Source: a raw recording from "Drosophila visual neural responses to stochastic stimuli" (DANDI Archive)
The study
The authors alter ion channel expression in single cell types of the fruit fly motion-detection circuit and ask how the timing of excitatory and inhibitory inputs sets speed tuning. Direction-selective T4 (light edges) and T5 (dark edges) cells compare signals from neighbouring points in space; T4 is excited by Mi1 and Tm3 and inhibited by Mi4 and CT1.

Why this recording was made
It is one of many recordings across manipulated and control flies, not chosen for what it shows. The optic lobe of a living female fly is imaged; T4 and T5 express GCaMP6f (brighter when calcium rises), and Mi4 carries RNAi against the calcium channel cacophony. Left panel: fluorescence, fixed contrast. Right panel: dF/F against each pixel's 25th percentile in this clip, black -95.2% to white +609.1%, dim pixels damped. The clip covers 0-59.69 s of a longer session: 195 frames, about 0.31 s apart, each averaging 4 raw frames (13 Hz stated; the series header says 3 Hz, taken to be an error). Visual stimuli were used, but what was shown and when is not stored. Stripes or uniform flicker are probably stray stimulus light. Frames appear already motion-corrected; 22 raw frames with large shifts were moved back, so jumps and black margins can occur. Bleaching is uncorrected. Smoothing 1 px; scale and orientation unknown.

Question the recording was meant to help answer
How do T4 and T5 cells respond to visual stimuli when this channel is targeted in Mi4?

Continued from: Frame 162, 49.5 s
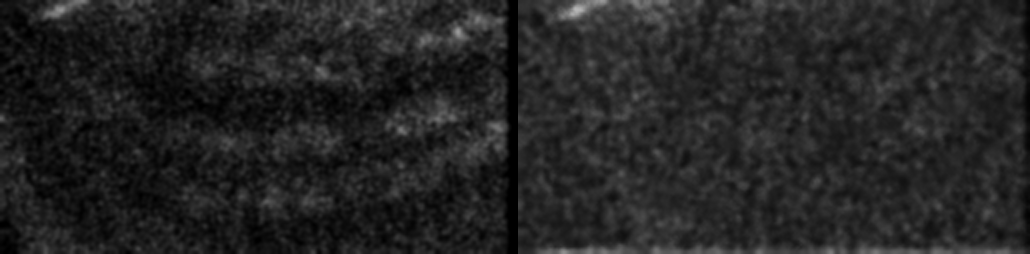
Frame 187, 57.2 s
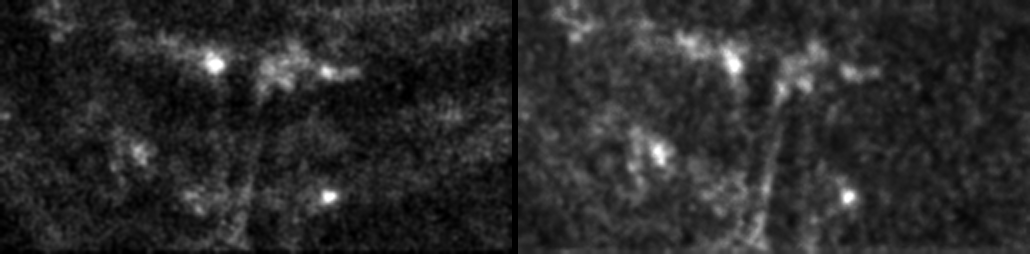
The T4/T5 population now enters a third strong response, which again begins near the starting end. At 56.6 s lower processes there and patches of the upper band rise; at 56.9 s an upper-band spot next along is bright, with a thin neurite descending from it; by 57.2 s the adjacent cluster, the paired lower swellings and a compact lower-strand focus are active, while the far end stays near baseline. Raw signal and dF/F agree, so calcium entry is the likely cause, and the order resembles 32.0–32.9 s. The background light begins to rise with it, as in both earlier episodes, so a repeated light edge acting on T4 is the likeliest drive.

A crossing neurite can now be followed to the cluster, strengthening the idea that they belong to the same cells.

Earlier, the light finishes dimming by about 51 s. The upper-margin process is silent by 50.8 s, when far-end processes of two bands rise modestly; one lingers faintly at 52.0 s. A separate far-end transient in the upper and lower bands at 54.2 s fades within about a second, although the light is then steady and dark, so some activity may be spontaneous. The strong onsets at 7.7, 32.0 and 56.6 s are about 24.5 s apart, matching the light cycle, which makes a repeating stimulus likely. Mi4's effect still needs controls.

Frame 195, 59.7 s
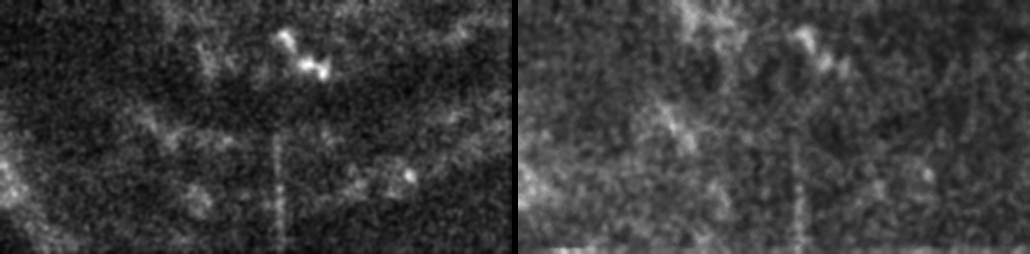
The third response moves away from the starting end as before, with neighbouring T4/T5 processes taking over in turn. At 57.5 s the upper cluster and its far terminal strengthen in raw GCaMP6f and dF/F. By 58.2 s the part of the cluster nearer the start weakens, while the curved arm that was active in both earlier episodes lights up beside the terminal and stays strong at 58.5 s. The tissue also shifts between these frames, so part of this switch may be a change in view, but the same cells probably respond each time.

Several parallel neurites stand out at 57.5 s, one descending directly from the starting-end spot. An oblique one then fades, while a straighter neurite further along becomes prominent from 58.2 s. These are probably separate columnar axons recruited with their terminals, so "the crossing neurite" may not always have been one process.

Starting-end processes decline after 58.5 s, but activity passes on rather than ending. The paired lower-strand swellings and a process in the lower corner rise at 58.5–59.1 s, and the middle strand is active from 58.8 s, first at its varicosity and by 59.7 s nearer the starting end, the same backward advance as in the earlier episodes. The upper arm and terminal remain raised, the upper margin brightens at 59.7 s, and the light is still increasing when the clip ends. Without controls it cannot show what Mi4 knockdown changes.

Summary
T4 and T5 neurons detect moving light and dark edges by comparing excitation and inhibition from neighbouring points in space, and GCaMP6f reports the resulting calcium in their processes. Strong episodes begin at 7.7, 32.0 and 56.6 s, about 24.5 s apart. Each starts at one end of the labelled bands and passes within about a second to upper-band varicosities and thin neurites further along, as expected if an edge crosses successive retinotopic inputs. Later processes follow: the middle strand, whose activity advances back toward the starting end, then the upper margin and a compact lower-strand group (strongest at 11.7 and 35.1–35.7 s). The first two episodes last roughly 5–6 s; the clip ends during the third.

The background light rises, holds and falls on the same cycle, in other flies of the dataset as well, so it is probably light from the display. Strong episodes occur while it rises. Weaker, local responses occur as it falls, crossing from the starting end to the far end at 22.5–26 s and moving toward the starting end at 47–49.5 s. Some bursts match no change in light: far-end activity at 0–5 s, a paired flash at 3.4 s, a strong far-end burst at 42.8 s and a small one at 54.2 s. Dark troughs in dF/F come mainly from the added light, and straight-edged losses (10.2–11.4 and 34.5–34.8 s) from missing data.

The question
Partly. With Mi4 targeted, labelled T4/T5 cells still give strong, local calcium responses that recur with the light cycle and spread in a similar order. Their visual drive therefore survives. Because the strong responses accompany increasing light, T4, which responds to brightness increments [PMC5582866], is the likelier source, and T5 may supply the weak responses during dimming; this is inference from stray light, not a stimulus record. Two control flies also give strong local responses on the rising part of the cycle, so this timing is not peculiar to the knockdown.

The movie cannot show what the manipulation changes. Different flies, imaging planes and visual locations prevent comparing sizes, stimulus direction and speed are not stored, and knockdown strength is unknown. T4 and T5 share the label, and T5, which lacks Mi4 among its main inputs [PMC6338461], could carry part of the response. Speed tuning, direction selectivity and loss of inhibition cannot be read here.

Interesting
1. Different strands respond in separate phases and in opposite order: the upper-band cluster leads and activity moves away from the starting end, while the middle strand follows about a second later and advances toward it (9.5–11, 32.9–34.2 and 58.8–59.7 s). They may be lobula plate layers preferring different directions. Moderate confidence in the order, low in the layer identity. Test with edges in four directions, a layer marker and separate T4 and T5 drivers.

2. Thin neurites brighten with particular terminals (8.3, 32.9, 48.6, 56.9 and 57.5 s). Calcium may enter along the axons of single columnar cells as well as at terminals. Moderate confidence in the association, low in shared identity. Test with sparse labelling and fast volumetric imaging.

3. Neighbouring terminals differ in duration: one upper-band terminal stays active for several seconds and decays last (to about 14.5 s, and past 37 s in the second episode), while its neighbours fade within a frame or two (11.4 s). Slow motion, or altered inhibition after Mi4 knockdown, could cause this. It recurs, so moderate confidence in the difference, low in the cause. Test with flashes and edges of known speed in knockdown and control flies, using a calcium-insensitive reference fluorophore.

